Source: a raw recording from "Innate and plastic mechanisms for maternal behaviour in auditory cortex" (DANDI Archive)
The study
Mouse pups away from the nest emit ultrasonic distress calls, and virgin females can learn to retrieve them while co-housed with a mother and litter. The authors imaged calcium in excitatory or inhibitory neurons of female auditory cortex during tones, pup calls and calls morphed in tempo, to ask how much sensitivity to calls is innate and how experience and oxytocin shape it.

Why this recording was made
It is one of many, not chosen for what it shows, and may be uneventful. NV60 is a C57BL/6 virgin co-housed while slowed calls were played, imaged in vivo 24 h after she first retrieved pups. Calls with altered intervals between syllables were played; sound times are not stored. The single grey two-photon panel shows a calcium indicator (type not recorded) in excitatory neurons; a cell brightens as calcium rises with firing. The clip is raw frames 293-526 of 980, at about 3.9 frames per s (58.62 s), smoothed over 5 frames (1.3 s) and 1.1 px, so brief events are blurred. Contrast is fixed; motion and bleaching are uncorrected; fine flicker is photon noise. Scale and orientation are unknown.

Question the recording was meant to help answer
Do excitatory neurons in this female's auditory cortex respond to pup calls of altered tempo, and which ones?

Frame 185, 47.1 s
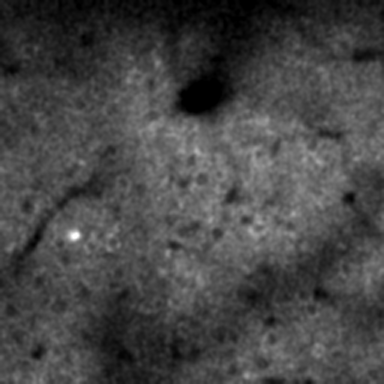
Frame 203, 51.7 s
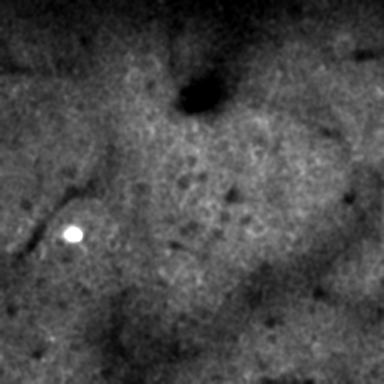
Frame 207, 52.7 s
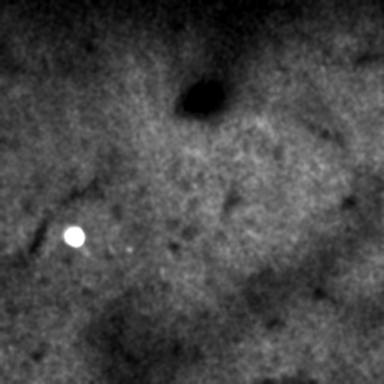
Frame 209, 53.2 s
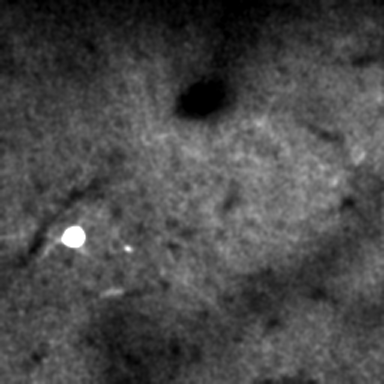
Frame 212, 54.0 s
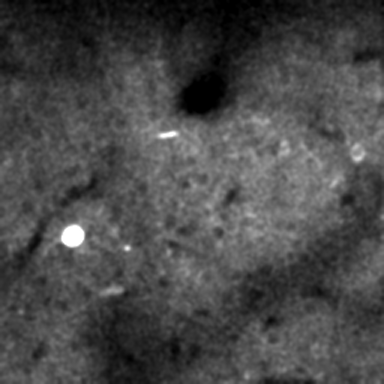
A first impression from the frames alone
A short process peaks about 1 s after the adjacent soma, then is strongly active again with that soma silent. Seen: the soma is bright by 40.2 s and peaks near 41.0 s. The process beside it starts at about 41.2 s, peaks near 42.2 s and outlasts it. At 53.5-56.1 s the same process, with the same place and shape, reaches near saturation while the soma stays dark. The first event is in still tissue, and the second persists after the tissue has resettled. Known: dendrites can have local calcium spikes, and separate neurons can fire in sequence. Inference: this is either a branch with its own calcium events or a neighbour that follows this soma on one occasion only. The 1 s lag is too long for simple back-propagation and is close to the smoothing window.

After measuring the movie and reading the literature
A neighbouring process fires separately from a cell
In one mouse's auditory cortex, a bright rod beside a nerve cell lit up about a second after the cell once and lit up without it twice, so it is more likely part of another neuron, although the rod could not be traced to any cell.

The test that would decide this, tracing the rod in a z-stack, cannot be run, so whether the rod belongs to the soma stays open. What follows rests on one soma, one rod, one soma event and three rod events in one mouse.

The pixels show what the first reader described. A ring-shaped soma brightens, peaking at 41.2 s, and a rod at its right edge peaks at 42.2 s. The half-rise lag is 1.30 s. Undoing the five-frame mean leaves about 1 s, though clipped pixels make that approximate. The tissue is still during that event. At 53.2-56 s the rod fires again, equally brightly, with the soma at baseline. A 2 px movement hides the onset of this event, but the soma is back in focus at its peak. In a second recording of the field the rod fires once more with the soma silent; in a third, neither is active. The rod is therefore alone in two of its three events.

A comparison inside the same frames helps. The soma has a branch at its upper left. With a mask drawn by geometry, the branch follows the soma (r 0.75) and not the rod's trace (r -0.01), and peaks with the soma. The rod does not. Faint signal on its far side in all three events hints that it runs away from the soma, but I chose that region after looking, and its time course is only weakly matched. I infer a different neuron, about 80%.

Several measurements speak the other way. For this pair alone, such close timing has a chance of 2.6-5.1%. Some nearby pair with a similar lag appears in half of shuffles, but the movie has more than expected (3 against 0.66, p 0.012), partly through a burst near the movement. The soma's corner next to the rod stays brighter during the rod's first event, and the two traces correlate 0.66 around the second, where the movement may be the cause. Shared sound drive with different latency is possible but sound times are not stored.

A dendrite of the same cell firing on its own gets about 12%, and the full late-start version 8%. Where continuity was traced, isolated branch events were rare, though branches sometimes outlasted global events (PMC6821494), and crossing dendrites of other cells are a known cause of false local signals (PMC6974354).

The source paper was unreadable; its abstract does not treat this. The finding is real in the pixels but most likely ordinary.

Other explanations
1. Same neuron, a proximal dendrite with its own calcium events (about 12%). For: adjacency, alignment, the one sequence (2.6-5.1% chance for this pair alone), lingering signal at the near soma corner, and a published precedent for branches outlasting global events. Against: a solo event as large as the paired one; the known branch is synchronous while the rod is at 0.05 dF/F (about 1 MAD) at frame 160; isolated branch events are reported as rare.

2. Shared sound drive with different latency in two cells (a sub-case of the best explanation, perhaps 20-30%). For: a sound experiment; offset responses are common (abstracts only). Untestable: no sound times. Against: the rod's 2 other events have no soma partner.

3. A partner driven by this soma (under 3%). A 1 s lag far exceeds synaptic delay (established knowledge).

4. Motion, smoothing or excerpting artefact (about 3%). Event 1 is in still tissue; event 2 persists after resettling; ring control flat. Focus shift could affect the onset of event 2.

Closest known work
Nearest: PMC6821494 (Kerlin 2019, opened): L2/3 and L5 motor-cortex dendrites imaged with soma or trunk; isolated branch events exist but are rare, and some branches outlast global events by hundreds of ms to seconds. Same: a process active without a soma. Differs: there continuity is traced; here the rod starts about 1 s late and is untraced. Left as new: nothing beyond one unexplained late start, n = 1.

PMC6974354 (Francioni 2019, opened): L5 V1; branch-specific events under 3%; warns that crossing dendrites of other labelled neurons and movement can pass for local signals, the explanation favoured here.

PMC13475495 (opened): CA3; proximal dendrites closely track the soma; a dendrite of another cell is marked in the same field.

PMC9233502 (opened): auditory-cortex L2/3 tuft and basal dendrites with z-stack tracing; no such lag in the passages read.

PMC6664352 (opened): review; GCaMP decay 0.14-0.55 s and limits of compartment inference.

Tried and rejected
Smoothing as the cause of the lag: rejected by inversion, within the limits set by clipping. Motion or defocus of the soma in event 2: rejected for the peak, not for the onset. A first test of rec_15981151 with a wrong registration (6.3, 2 px) found no rod event; with the image-matched shift (12, 3 px, r 0.977) it is clear. A first event count used too low a threshold and lost both structures; replaced by a check. In the replacement the far more numerous lagged pairs in the main movie (45 against 23) come with a burst near frames 205-220; the other two movies show no excess (p 0.33 and 1.0 for nearby pairs). Rod as part of the forked body at (190,140) active in rec_15981153: not supported, the rod stayed silent, which also weakens the far-side continuation argument. Branch mask chosen by brightness: replaced by a geometric mask. The high lagged rod-soma correlation (0.96 at 6 frames) comes from a single event and is not evidence of coupling.

